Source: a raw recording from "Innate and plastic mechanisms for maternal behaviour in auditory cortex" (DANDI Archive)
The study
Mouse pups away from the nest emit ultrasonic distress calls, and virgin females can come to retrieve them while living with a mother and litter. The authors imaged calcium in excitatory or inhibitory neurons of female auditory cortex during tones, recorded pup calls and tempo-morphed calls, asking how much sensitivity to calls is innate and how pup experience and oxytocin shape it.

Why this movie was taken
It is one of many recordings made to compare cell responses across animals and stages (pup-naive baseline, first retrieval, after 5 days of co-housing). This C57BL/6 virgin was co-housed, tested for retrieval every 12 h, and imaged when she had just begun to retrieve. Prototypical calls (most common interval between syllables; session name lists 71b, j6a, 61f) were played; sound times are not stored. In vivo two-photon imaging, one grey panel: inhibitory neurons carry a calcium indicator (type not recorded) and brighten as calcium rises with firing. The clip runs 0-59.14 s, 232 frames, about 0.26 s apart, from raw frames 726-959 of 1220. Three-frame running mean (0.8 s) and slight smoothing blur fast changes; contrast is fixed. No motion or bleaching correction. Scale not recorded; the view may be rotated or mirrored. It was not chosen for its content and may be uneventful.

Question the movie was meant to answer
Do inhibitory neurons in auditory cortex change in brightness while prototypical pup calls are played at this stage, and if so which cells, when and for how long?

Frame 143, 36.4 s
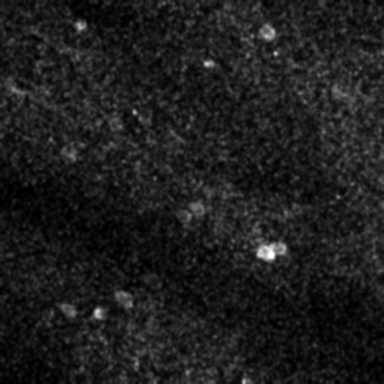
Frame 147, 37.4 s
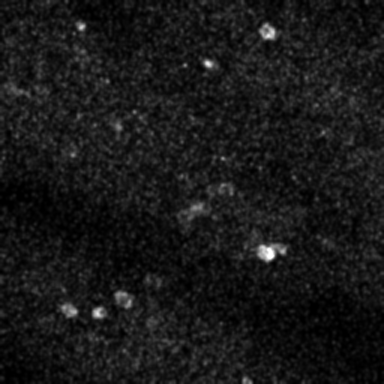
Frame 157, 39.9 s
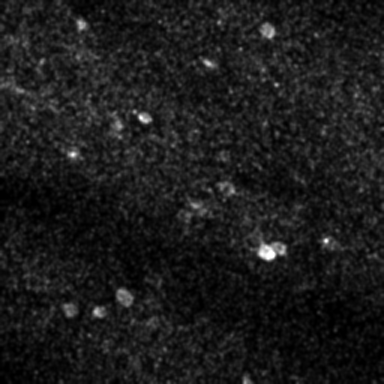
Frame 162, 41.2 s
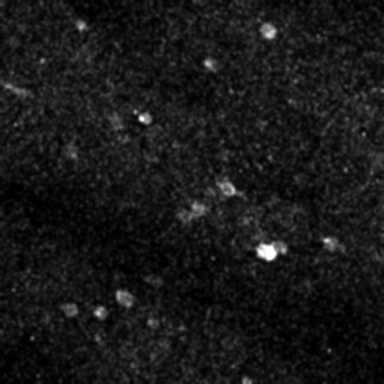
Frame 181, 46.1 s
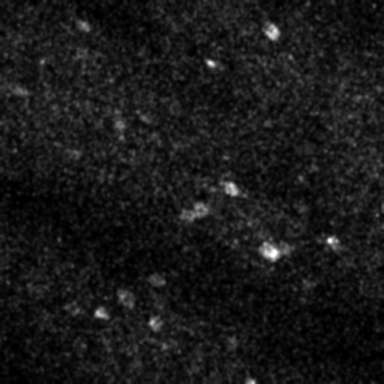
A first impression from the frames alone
A nearly silent inhibitory neuron gives one strong transient of about 3 s, in a plane that differs from its other bright moments. Frames: this soma is bright at 0-0.8 s, faint or absent for most of 3-39 s, very bright at 39.9-40.5 s and still bright at 42.2 s, then faint by 43.8 s, while its punctum persists. It brightens again near 47.1 s. The diffuse edge soma is clear at 0-0.8 s and again at 47.1 s but not at 40.5 s, so the first and last bright moments may share a displaced plane while the 40 s rise does not. Knowledge: spiking raises somatic calcium and clearance lowers it over about a second or more. Inference: 40 s is true sparse firing, whereas 0.8 and 47.1 s may be mostly refocusing. A single large event in a rarely active inhibitory cell is what a selective call response could look like, but arousal or spontaneous firing fits equally well.

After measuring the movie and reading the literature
A real burst, partly shared with neighbouring cells
One inhibitory nerve cell in a mouse's hearing cortex brightened about five-fold for two to three seconds, most likely true activity and not a focus change, but it was one of four such events in a minute, 5 of 17 other cells brightened with it, and nothing recorded can tie it to a pup call.

First, what cannot be tested: sound times, behaviour and unaveraged frames are missing, so no statement about pup calls or selectivity can be checked.

What is seen is a real transient. A small inhibitory soma in the upper left rises from about 200 to 1229 units at 40.45 s and is back near baseline by 43.3 s, with 2.3 s above half maximum. The punctum beside it does not step, the edge soma does not rise, lateral shift is at most 0.6 px and the outline keeps its shape. The one real displacement in the clip, at 45.6-50 s, takes the tissue to another plane and back without lifting the soma above 571. The plane index does follow the soma loosely (r about 0.5), so a small axial share remains possible. Averaging of three frames could blur this event but not make it; at five frames it is still 5.3-fold.

The rest of the description needs correcting. The soma has four events in 59 s, not one. The brightness at 0-1.3 s persists with zero lateral shift and a clear punctum, with a plane index far from the displaced plane, so it is best read as a second large event and not as refocusing; the 47 s event does coincide with displacement and stays ambiguous. 'Nearly silent' is unsafe in an excerpt that opens in mid-event.

The cell was not alone, though not part of a uniform wave either. At 40 s, 5 of 17 other cells are elevated and 12 are not; a coincidence that large is not exceptional over the whole clip (P=0.15). Its partner-pair neighbour is elevated at 4 of 4 events. Field surges coincide with its activity in 4 of 5 cases over two movies, but only 4 of its 8 peaks fall on a surge, the largest surge misses it, and several correlations vanish without the 40 s event. I put a shared event at 0.6. Its cause is untested.

In the naive movie of the same mouse and field, the position-matched cell has four peaks above 550 units, one of which passes the stricter rule, so activity predates pup exposure. Sparse transients in other cells occur in 4 of 5 other movies. The taller peak at first retrieval is one cell in two excerpts, a lead only.

The source paper could not be read; its abstract concerns inhibitory tuning. The nearest paper opened, PMC7459331, describes sparse auditory cortex cells with prolonged bursts locked to trained sounds. Without sound times, this movie adds only one more example of a sparse bursty cell, here inhibitory, and nothing general.

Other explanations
1. Focus or axial movement, 0.05. For: the plane index follows the soma trace, r=0.51-0.55 over frames 6-175, and rises from about 0.12 to 0.15-0.17 at 40 s. Against: index still 0.13-0.15 at frame 165 and 0.11 at frame 176 when the soma is at baseline; punctum and footprint unchanged; the displacement sweep peaks at 571. Movement along another axis is not excluded. 
2. Neuropil contamination, 0.01: field median +30, soma about +1000 after annulus subtraction. 
The remaining four concern the cause and are untested. 
3. Call-evoked response, about 0.3: calls were played, but sound times are not stored. 
4. Selective for one call, about 0.05: two large events and two smaller ones, 5 of 17 cells co-elevated, activity before pup exposure. Repeats of one call could still give this pattern. 
5. Arousal or movement, about 0.3: no pupil or treadmill record; no drift at 40 s. 
6. Spontaneous burst, about 0.35.

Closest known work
Nearest opened: PMC7459331 (passages): about 5% of L2/3 auditory cortex neurons give prolonged bursts reliably to a trained sound. Same: rare large two-photon calcium events in auditory cortex. Differs: sound-locked and repeated, trained animals, no inhibitory identity in the passages read.
PMC4460767 (opened, passages): VIP cells in A1 fire spontaneously at 0.85 Hz against 4.2 Hz for PV. Same: quiet inhibitory cells. Differs: loose-patch, anaesthetised, tones.
PMC6751373 (opened, passages): movement changes spontaneous and evoked firing heterogeneously. Same: behavioural-state rival. Differs: extracellular spikes, no pup calls.
PMC8387235 (opened, passages): cortical pup-call responses grow up to retrieval onset. Same: co-housed virgins. Differs: tetrodes and photometry.
PMC6338468 and PMC13431271 (not opened; openings): synchronous interneuron neuropil in striatum; auditory cortex activity during retrieval.
Left as new: nothing general; one further example in an unidentified inhibitory cell.

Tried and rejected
Needed and not possible: alignment to sound times, repeats per call, behaviour, raw frames outside 726-959, unaveraged frames. 
Run: focus (punctum, edge soma, footprint, plane index), rejected as main cause. A first plane test by simple correlation was misleading because both template correlations rise with the signal, and was replaced by a two-template fit. Edge soma as depth marker: unreliable, it also rises at 36.7 s without drift. Neuropil: rejected. Matched averaging: the 5.5-fold event stays 5.3-fold. Correlations without the 40 s event: several vanish, so the shared-event claim was lowered from 0.75 to 0.6. 
Data handling: the 3-frame mean broadens and lowers the event and cannot create it; display ceiling clips 0.026% of pixels, making the peak if anything an underestimate. Excerpting makes 'nearly silent' unsafe: 59 s of 312 s, and the clip opens in mid-event. Single-plane imaging leaves small axial motion unresolved.

